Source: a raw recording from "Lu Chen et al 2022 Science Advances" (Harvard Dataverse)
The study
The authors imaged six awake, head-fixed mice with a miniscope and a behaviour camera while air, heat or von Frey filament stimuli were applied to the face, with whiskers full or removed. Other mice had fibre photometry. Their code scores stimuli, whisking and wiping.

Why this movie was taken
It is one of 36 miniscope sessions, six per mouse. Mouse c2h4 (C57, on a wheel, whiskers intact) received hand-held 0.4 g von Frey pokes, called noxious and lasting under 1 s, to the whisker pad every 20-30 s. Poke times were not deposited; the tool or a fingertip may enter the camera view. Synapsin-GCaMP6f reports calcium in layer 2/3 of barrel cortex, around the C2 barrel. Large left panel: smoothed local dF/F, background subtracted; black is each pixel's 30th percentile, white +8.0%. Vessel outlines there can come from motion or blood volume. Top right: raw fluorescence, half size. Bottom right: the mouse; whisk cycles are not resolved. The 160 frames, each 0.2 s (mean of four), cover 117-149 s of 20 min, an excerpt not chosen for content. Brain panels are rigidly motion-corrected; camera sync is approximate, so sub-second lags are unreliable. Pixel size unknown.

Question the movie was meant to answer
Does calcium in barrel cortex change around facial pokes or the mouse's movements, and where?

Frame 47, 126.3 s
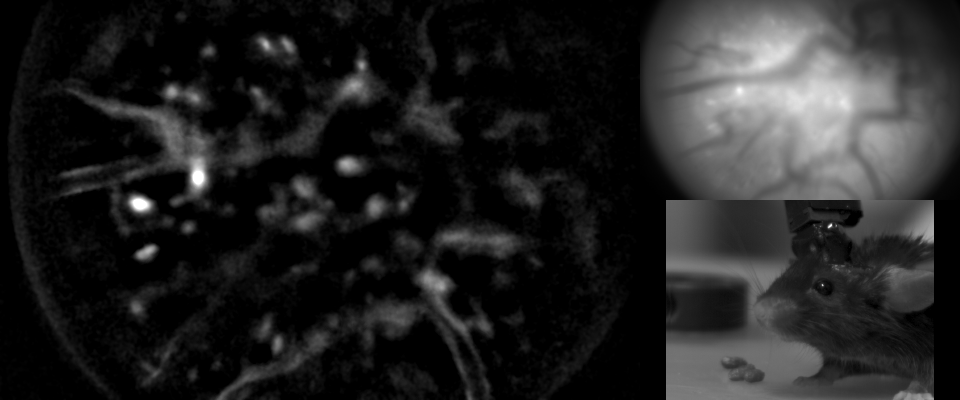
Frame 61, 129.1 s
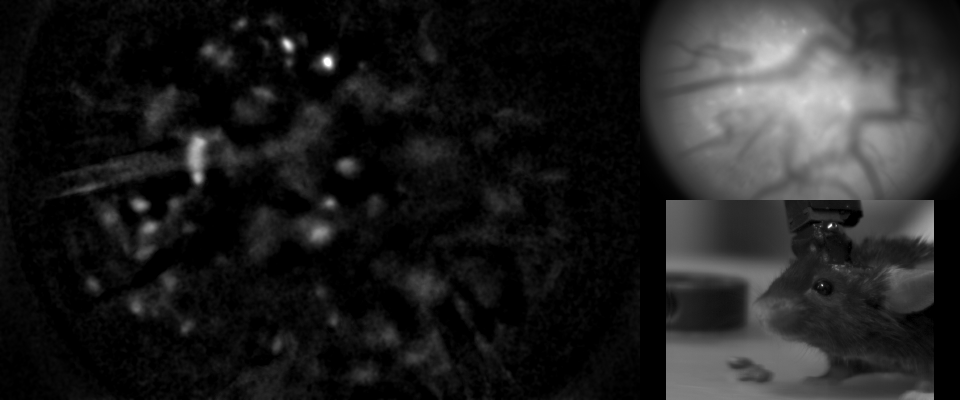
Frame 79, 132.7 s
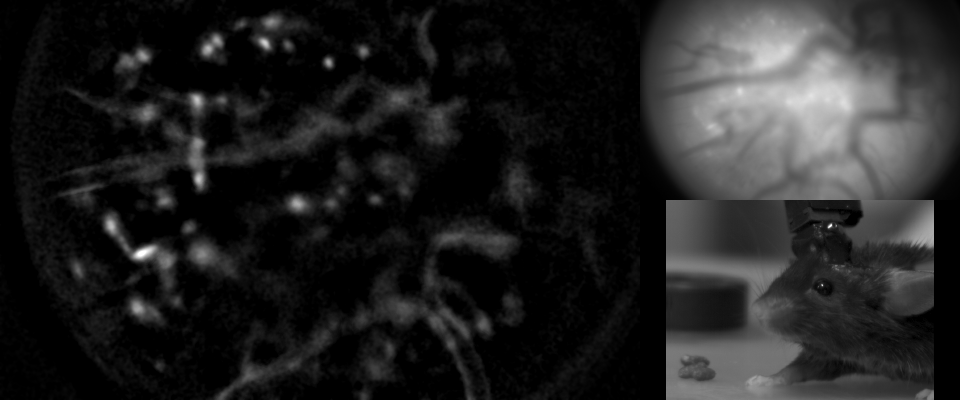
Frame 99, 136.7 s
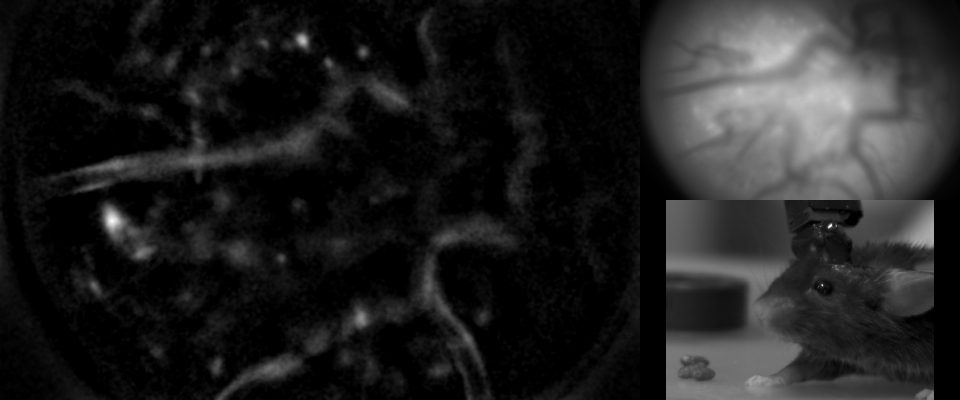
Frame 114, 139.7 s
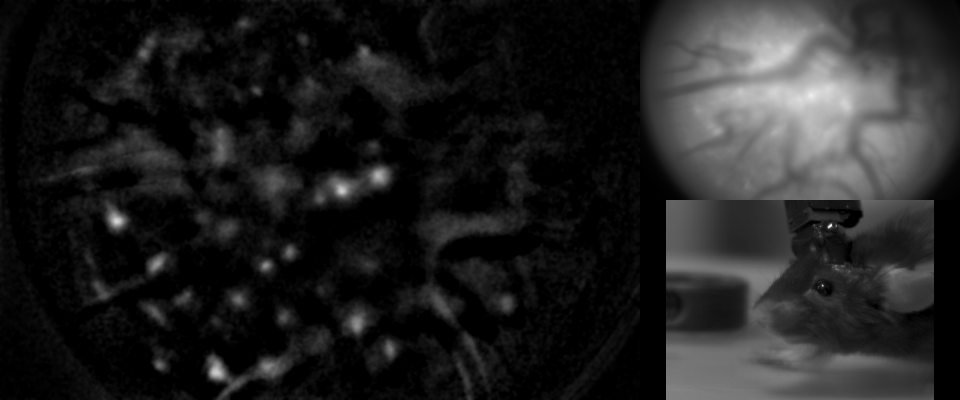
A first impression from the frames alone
A vessel-wall site is a dark notch during dilation and a bright spot or crossing bar afterwards. Seen: while the vessel is dark and wide (120.4-123.8 s and 140.5-144.4 s), a small dark notch indents the bright tissue on its lower wall. At apparently the same position a very bright spot stands at 126.1-126.9 s, lengthens into a bar across the vessel by 127.9 s, becomes T-shaped at 129.7 s and beaded at 132.5 s, then fades by 136 s. A spot returns there at 146.2-149 s. The notch-to-spot match suggests a small branch or penetrating vessel, so the 146 s spot is less secure as a cell than the notes say. But the 126 s spot is also bright in raw fluorescence and exceeds the large vessel's own brightening, which simple unmasking explains poorly. Inference: a perivascular neuron or a neurite over the vessel, uncovered as the branch narrows, or a branch with its own slow diameter change. Lengthening over seconds is too slow for an ordinary dendritic spike.

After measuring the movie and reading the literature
A neuron-like spot and process beside a vessel
A bright spot beside one brain blood vessel brightened three times like an active nerve cell, and a thin process across the vessel brightened with it in two of those three events; the dark notch seen there earlier comes from how the picture was normalised.

Beside the lower wall of the upper vessel sits a compact source that brightens three times in raw fluorescence, by 31, 12 and 22 counts. None of 18 other positions along the same wall matches it in any event, although all share the vessel's changes. From it a bar crosses the vessel image and branches at the upper wall; a short process leaves to the lower left.

Limits first. There is no plasma dye or structural stack, so identity cannot be tested here. Two of the three brightenings coincide with vessel recovery and take over 1 s; only event 2 rises quickly (0.4 s) with no preceding dilation. The bar follows in two of three events, and its middle gained little in event 2. One-photon imaging sums depth, so two neurites could overlap. Averaging to 0.2 s frames could not make a delay of several frames, but 32 s of 20 min gives only three events.

The notch comes from normalisation. In raw data the site is no dimmer relative to its flanks in dilation (1.060) than before (1.057), whereas its 30th-percentile baseline is relatively high (1.091). With a quiet baseline the dent goes from -2.81% to +0.35% and from -1.77% to +1.31%. The site is dark in the display before any dilation. Nine of ten other active sites with a raised baseline are dark in the same way, and one stays dark with the quiet baseline; that count is partly true by construction. The notch therefore does not suggest a branch vessel, and no dark branch is seen.

Simple unmasking does not explain the bar. The vessel/tissue ratio had recovered by 126.3 s while the mid-bar was under half its later size, and fitted models predict 4.2 to 6.1 counts in event 3 where -2.2 to +2.0 is seen.

The lengthening in event 1 is a delay whose sign held for nine of nine flank choices but whose size ranged from 0.2 to 1.6 s. It is seen once, and its cause is untested.

The best reading is a neuron with a neurite crossing the vessel; whether they are one cell is even odds. Somatic events that do not reach the dendrite are known (PMC6974354), so the dissociation is ordinary in kind. In the same mouse's whisker-off session a spot lies 1.1 px from the predicted place and lights without a bar. The source paper could not be read. Counting spot events with and without the bar over 20 min, and a stack with plasma dye, would decide.

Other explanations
1. Small branch or penetrating vessel with its own diameter change (0.05). For: straight, crosses the vessel, lasts seconds. Against: no static dark line, none appears in dilation with a quiet baseline; event 2; spot without bar in event 3.

2. Steady-gain neurite uncovered as the large vessel narrows (0.08 for the lengthening). For: event 1 lengthening follows dilation. Against: vessel/tissue ratio was 0.808 at 126.3 s and 0.815 at 128.1 s, when mid-bar was 4.1 of 9.5 counts; fitted spot x transmission models predict +4.2 to +6.1 mid-bar counts in event 3, seen -2.2 to +2.0. The model fits poorly in the upper bar (R2 0.11-0.29) and assumes one transmission value for the site.

3. Two cells or neurites overlapping in projection (0.4). For: event 3, late upper peak, weak mid-bar gain in event 2. Against: spot and upper end rise in the same frames in event 2.

4. Sub-pixel motion (0.03): shifts too small, 0 of 18 wall controls match.

5. Sensor-column or display artefact (0.03): lateral branches, absent in event 3.

6. Glial or mural calcium (0.06): slow rises would fit; synapsin expression makes it unlikely (established knowledge).

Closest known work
Nearest: PMC6974354 (opened, passages): soma-dendrite GCaMP6s in V1 layer 5; about 40% of somatic transients fade before the distal tuft. Same: somatic events with and without the dendritic part. Differs: two-photon, layer 5, identified cells. Left as new: at most the delayed lengthening, seen in 1 event.

PMC12119086 (opened, passages): vessels act as time-varying occluders. Same: the main confound. Differs: GFP; no notch from an active cell's own baseline in the passages read.

PMC6664352 (opened, passages): review; dendritic calcium from back-propagating spikes attenuates with distance and is far faster than seconds.

PMC13475495 (abstract only): CA3 dendrites, slow global calcium events.

PMC8211867 (abstract only): apical-dendrite imaging in macaque cortex.

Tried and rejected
Branch-vessel reading. Unmasking model. Leaky-integral model of the spot: fits events 1-2 (tau 0.6, 1.3, 1.7 s; r 0.97-0.93) but also predicts a bar in event 3, so not general. Precise delay of about 1 s: withdrawn, it depends on the flanks. Pixelwise anti-image correlation: mixed (-0.32 in the first dilation, +0.12 in the second; nan), not used. With a 138.7-139.7 s baseline, when the cell has not fully settled, the notch is still faintly visible. Import failure in a check.

